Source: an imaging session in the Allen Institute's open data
# A patch of visual cortex falls into step while its mouse keeps running

A running mouse is expected to have a desynchronised cortex, in which neurons fire largely independently of one another. In this recording of 3,295 neurons in primary visual cortex, that held for about half an hour. Then the neurons began to rise and fall together, in irregular surges up to several times a second. By the end of the session the variance of this fast shared activity had grown about sixfold, although the mouse was running as fast as before. Meanwhile one thin band of cells, the band that answers a change of scene first, lost about half of its activity.

The neurons' preferences for what was on the screen changed little while the synchrony was building, and running remained the stronger influence on how well they reported it. The session therefore separates three properties of a circuit: what its cells prefer, how strongly they answer, and how they are timed against each other. The cause of the slow change is unknown, and the microscope's own laser is among the suspects.

## The circuit and the experiment

Signals from the eye reach primary visual cortex through the thalamus. They arrive mainly in layer 4 and spread to layers 2/3 above and layer 5 below. Local excitation amplifies them, inhibitory neurons restrain them, and modulators such as acetylcholine adjust the whole circuit to the animal's state.

The mouse was a female of about six and a half months. Her neurons, excitatory and inhibitory alike, made the calcium sensor jGCaMP8s, tethered to ribosomes so that it stays mostly in cell bodies. The two classes cannot be told apart here, but most cortical neurons are excitatory. A two-photon microscope followed eight stacked planes, each 400 µm square, at nominal depths of 28 to 264 µm, 10.7 times a second.

She watched films for 76 minutes, with no task and no reward. First came 26 minutes of unrepeated clips, then one 81-second film shown 20 times, then 24 more minutes of unrepeated clips. Her head was fixed, but she was free to run on a disc. She did so 64% of the time, typically at 39 cm/s and in bouts of about four seconds. Nearly every part of the repeated film was thus seen both running and still.

Below, ΔF/F is a cell's brightness change relative to its recent resting level. A transient is a sharp rise well clear of noise, probably a short burst of spikes. "Early" means minutes 5 to 25 and "late" the last 20 minutes. All measurements come from this one session.

## The population becomes synchronous

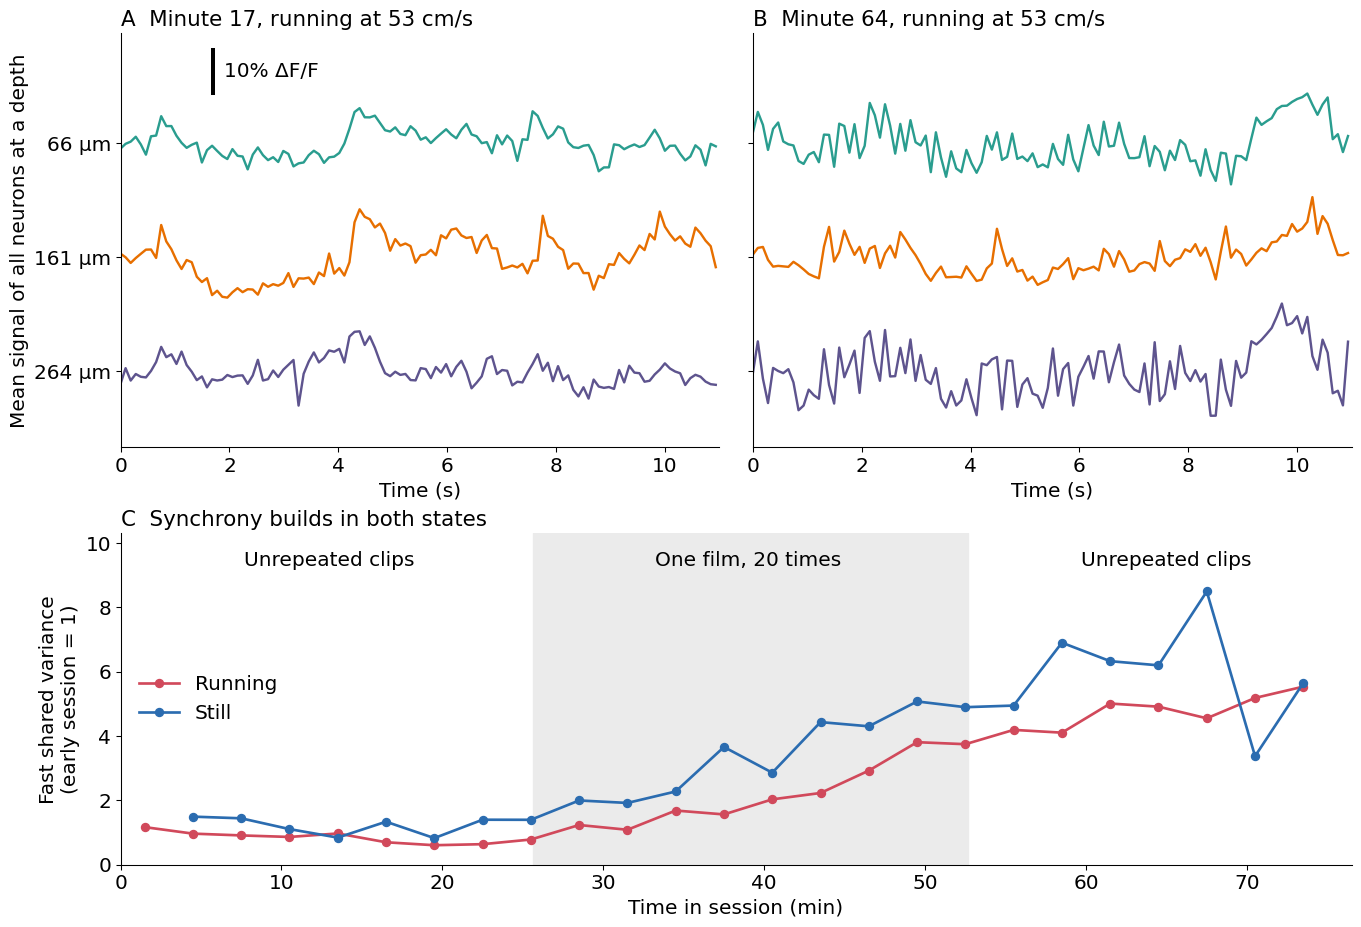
Panels A and B show typical stretches of running at the same speed. Early on, the population's activity swelled and ebbed over seconds. Late in the session it flickered. The variance of the population's mean signal at frequencies above 1.5 Hz grew 5.7-fold, or 2.4-fold in amplitude. Growth was greatest at 3 to 4 Hz, about sevenfold, against twofold or so below 1 Hz. The flicker came in short, irregular runs with no distinct frequency peak, and at this frame rate it could include faster activity.

The neurons were not more active overall: their average rate slipped from 3.5 to 3.1 transients a minute. They bunched their activity in time. Nearly silent fifths of a second, in which fewer than one neuron in 500 began a transient, rose from 5% to 32% of the time. Crowded ones, in which more than one in 25 did, rose from 0.8% to 3.3%. Ninety-three percent of neurons became more tightly coupled to the rest. Any two cells remained only faintly alike, their fast correlation rising from 0.003 to 0.017, but a faint tendency shared by thousands of cells makes a large collective signal.

Behaviour on the disc does not explain this. The growth was 6.1-fold during running and 6.0-fold during stillness. Running still lowered synchrony by about a quarter, yet the late running cortex was over four times as synchronous as the early resting one. Nor does a change of clips explain it, because synchrony grew 2.8-fold from the first five to the last five showings of the identical film. About 30% of the fast variance was locked to the film at both ends of that series, so evoked and internally generated surges grew together.

The flicker behaves like neural activity. A cell carried it four times more strongly during its preferred parts of the film than during its least preferred. The quietest cells carried about a quarter as much as the busiest, and resting brightness mattered little. It had the same sign in 99% of cells and survived subtraction of the surrounding glow. A wobbling brain, an unsteady laser or stray screen light would not produce that combination.

Other work offers candidate mechanisms. In awake mouse visual cortex, a stimulus made familiar over days evokes a rhythm near 5 Hz (J Neurosci 2021, PMC8018737). Here the growth did begin while the film was repeating. But it persisted through 24 minutes of fresh clips, so it was not a response to familiar pictures as such. Cholinergic input is known to desynchronise cortex (Front Syst Neurosci 2013, PMC3540901). One guess is that this input, or the inhibition that steadies the network, slowly weakened, letting excitation overshoot and collapse. With no pupil measurement, a slow fall in arousal despite continued running cannot be excluded.

Some sensor-expressing mouse lines also have epileptiform discharges (eNeuro 2017, PMC5604087). Those are very large, recur every few seconds and are usually absent from visual cortex. The surges here came faster, and even the biggest recruited a detectable transient in only about 9% of neurons within a fifth of a second. How far they spread beyond this patch is unknown.

## One band of neurons answers first

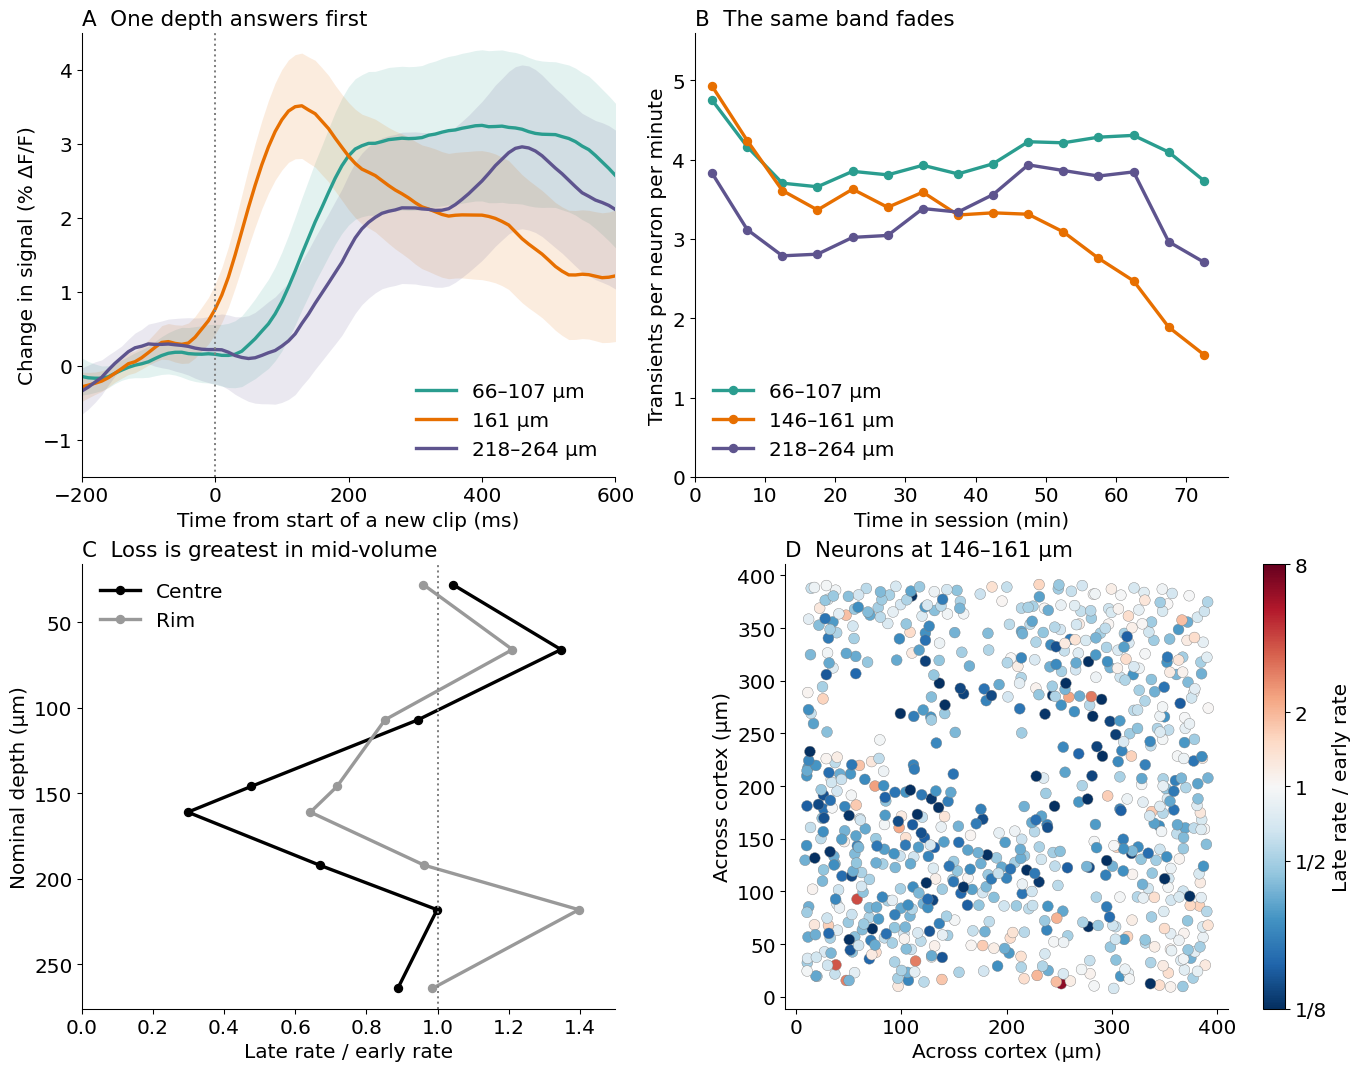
When a new clip began, neurons at 161 µm responded before the others (panel A). Across 55 clip changes they reached half of their peak about 100 ms ahead of neurons at 66 and 107 µm, give or take 50 ms. They also led the neurons at 146 µm, which were scanned at the same instant, by about 50 ms. Their own half-rise came at roughly 40 ms, although frames 93 ms apart blur absolute times.

During the repeated film the gaps were smaller. The 161 µm population led the three uppermost planes by 10 to 22 ms, while any lead over the deeper planes was too uncertain to measure. Its neurons also shared more of their preferences. Their film responses correlated at 0.075 on average, three times the value among neurons at 66 or 264 µm and matched only in the thinly populated top plane. The band had a sharp lower edge: its pooled response to the film correlated at 0.84 with that at 192 µm, but at only 0.37 with that at 218 µm.

Early, shared responses are what one expects of cells fed directly by the thalamus. The longer delay after an abrupt change of scene could arise if fast inhibition briefly holds back the cells downstream. A nominal depth of 161 µm would normally lie in layer 2/3. In this mouse, however, cell bodies were already crowded at 66 µm, and at 264 µm they became fewer and larger, 12.5 µm across against about 10.8 µm in the crowded planes. That looks like the top of layer 5. The depth labels may understate the true position, or the cortex may be compressed under its window. My guess is that the leading band is at or near layer 4; no anatomy confirms it.

## The leading band fades

The same band lost activity (panel B). At 161 µm the transient rate fell from 3.5 a minute early to 1.7 late, and at 146 µm from 3.9 to 2.4. Most of this fall came after minute 50, although the band's overall signal, small events included, was shrinking before then. Among the active neurons at these two depths, 51% more than halved their rate and very few doubled it. At 66 and 218 µm, transients became about a fifth more frequent, without any growth in overall signal. Near the end the decline spread: in the last eight minutes, rates during running at 107 µm and in the three deepest planes were about 25 to 40% below those of minutes 45 to 60.

The fading cells did not drift out of view. The focal planes moved by 1.5 µm at most, the cells kept about 95% of their resting brightness, and their noise was unchanged. Cells whose brightness stayed constant faded just as much, and the loss appeared in both running and stillness. The band's quick response to a new clip did not shrink, which argues against a closing eye or a general failure of visual input.

This band also joined least in the new synchrony. Fast shared variance grew 1.8-fold at 161 µm, against 6.2-fold at 66 µm and 5.2-fold at 264 µm. The late circuit thus had a quieter presumed input layer between upper and lower populations that surged together.

Slow adaptation of thalamic input could produce such a shift, but the geometry points elsewhere. The loss was greatest near the middle of the imaged field (panels C and D). At 161 µm, neurons within 120 µm of the centre kept 30% of their rate, while those at the rim kept 64%. The two fading planes were also the middle of the stack and its closest pair, lit at the same instant. Cortex has no reason to respect the position of a microscope, whereas heat or light stress should be greatest in the middle of the illuminated volume. Against that, brightly lit regions faded no more than shadowed ones, and the centre of the field also corresponds to a particular part of the screen. Both slow changes may be partly effects of prolonged imaging. They should not be taken for learning.

## Nearly every neuron follows the film, but rarely fires strongly

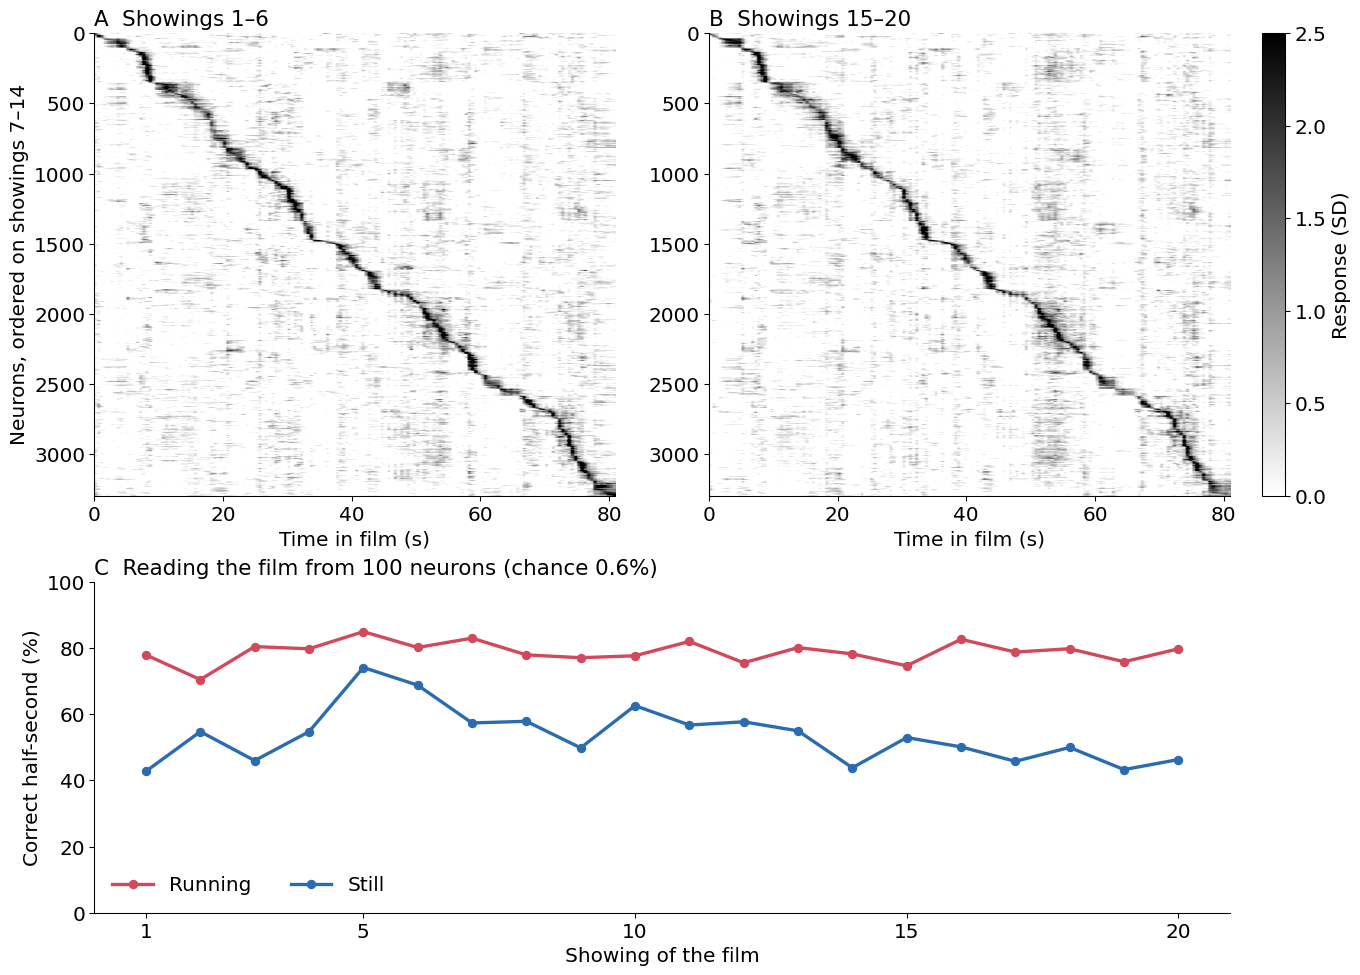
More than 99% of neurons followed the repeated film better than chance. The typical cell's average responses on odd and even showings correlated at 0.84, and the film accounted for about a third of its variance across the half-seconds of single showings. Preferred moments covered the film from beginning to end (panels A and B). Neighbours were barely more alike than distant cells, with response correlations of 0.06 within 20 µm and 0.04 beyond 300 µm.

Large events were nonetheless scarce. The median neuron produced 2.7 transients a minute, and nine in ten cells lay between 0.3 and 9.3. The busiest tenth supplied 29% of all transients. A typical transient raised brightness by 85% and decayed with a time constant of about 0.4 seconds; one in a hundred exceeded 300%. Transients clustered mildly, with 16% following the last within two seconds, where random timing would give about 9%. In a typical half-second, only 2.4% of neurons began one.

A typical active cell placed half of its transients in its favourite tenth of the film. Its lifetime sparseness, which is 0 for uniform activity and 1 for a single active moment, was 0.87, although so few events would score 0.64 even if unrelated to the film. Even at its best half-second, chosen on other showings, a neuron produced a transient only 41% of the time, against 3.5% for an arbitrary moment. Just 8% of cells did so on at least nine showings in ten.

The probable mechanism is a high threshold acting on broadly tuned input. Most cells are driven by the film, but only an unusually good match triggers a burst. Smaller events escape these counts, so spiking itself is less sparse than the figures suggest.

## Preferences outlast the change in timing

The first six and last six showings were about 19 minutes apart and differed greatly in synchrony, yet they drew nearly the same sequence of neurons. Among 2,646 reliably responding cells, the match between first and last response profiles was 93% of the match within either period. For 88% of them, the first favourite moment still ranked in the top tenth of their final responses. The exact peak stayed within a second in 47%. That sounds low, but it was only 52% when the showings were interleaved, and chance was 4%. Most apparent changes of favourite were therefore trial-to-trial variation among several good moments.

A hundred randomly chosen neurons were enough to identify which of the film's 162 half-seconds was on screen. During running they were right 81% of the time in the first five showings and 80% in the last five (panel C). During stillness, accuracy slipped by about seven percentage points.

Stability was not perfect. Whole-population patterns correlated at 0.35 between successive showings and 0.31 when ten showings apart. At equal running speed, the more synchronous showings were read slightly less accurately. The repeated film also ended before most of the fading, so preferences in the final 24 minutes are untested.

Responses to natural films are known to drift over weeks (Nat Commun 2021, PMC8397766). Over half an hour, preferences here were probably held in place by each cell's synaptic inputs, while the synchrony mainly rearranged activity within fractions of a second.

## Running amplifies responses and partly reshapes them

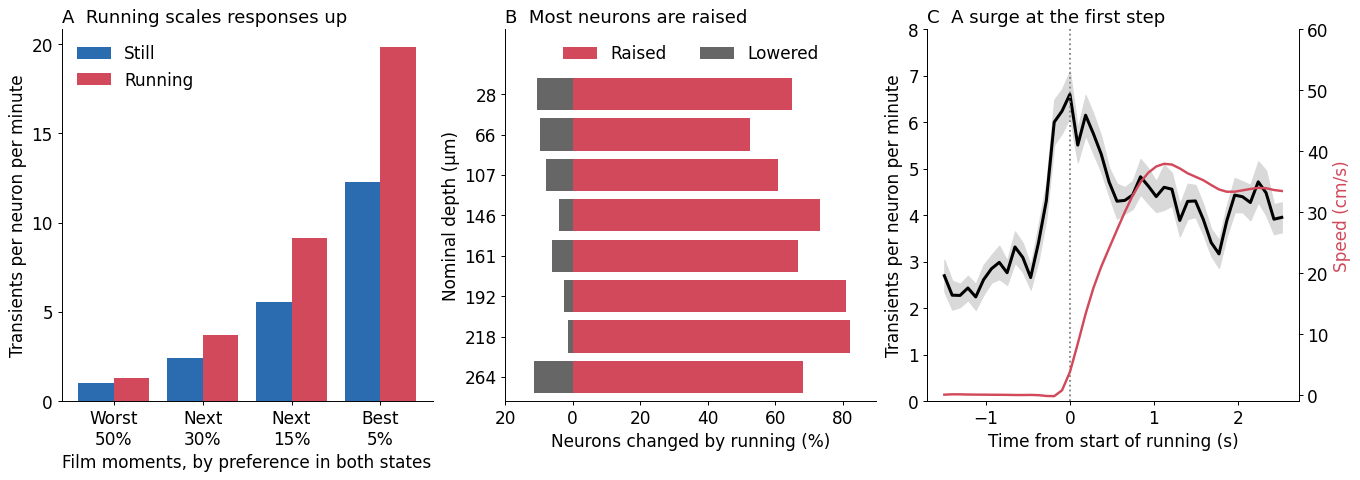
At matched moments of the film, running raised the average rate from 2.6 to 4.1 transients a minute. Most extra transients fell at moments a neuron already favoured (panel A). In its best 5% of the film, judged equally from both states, its rate rose from 12.3 to 19.8, and in its worst half from 1.0 to 1.3. The contrast between scenes grew about 1.5-fold, in step with the average rate, so responses became larger without becoming sharper.

Running raised activity in 71% of neurons and lowered it in 7%, where chance would give 2.5% each. The raised cells doubled their rate and the lowered ones lost about a third. This was a consistent trait of each cell: the effects in the first and second ten showings correlated at 0.83. Depth mattered too (panel B). The rate rose 1.25-fold at 66 µm, about twofold at 192 µm and 1.8-fold at 218 µm. In the deepest plane the gain fell back to 1.5, and 12% of cells were suppressed.

The benefit to the code was large. A hundred neurons identified the film moment 80% of the time during running and 52% during stillness, and running won on all 20 showings. The gap remained when both states contributed equally to the reference patterns. Amplification was not the whole effect, however. Response profiles in the two states matched at only 81% of the level their reliability allowed. The moments a cell liked least at rest gained 1.8-fold with running, and its resting favourites only 1.3-fold. Running thus reshaped preferences somewhat, perhaps by shifting the eyes.

Several classes of inhibitory neuron change their activity with locomotion (eLife 2016, PMC5030095). Cholinergic axons in visual cortex signal whether a mouse is moving, although stimulating them enlarged responses in layer 5 and not in layers 2/3 (eLife 2024, PMC11281783). Such inputs may raise the gain on visual drive here, but added excitation acting through a firing threshold could look much the same.

## The first step brings a surge

The population did not simply track speed (panel C). Across 108 starts from rest, its rate nearly tripled from 2.2 to 6.4 transients a minute as the disc began to turn. It settled to about 4.1 within a second, before speed peaked at 1.2 seconds. The film did not supply this surge. Around the 37 starts that fell within the repeated film, neurons produced 5.0 transients a minute, against 3.2 at the same film moments on other showings. A brief arousal signal, a copy of the motor command or an eye movement sweeping the image across the retina could each account for it.

Influence also ran weakly the other way, because the mouse tended to run at the same points in the film. Her speed on any two showings correlated at only 0.04, but this was beyond chance, and the averages of odd and even showings correlated at 0.39. A small part of what looks like a neuron's visual preference may therefore pass through behaviour: the scene prompts running, and running turns up the cortex.

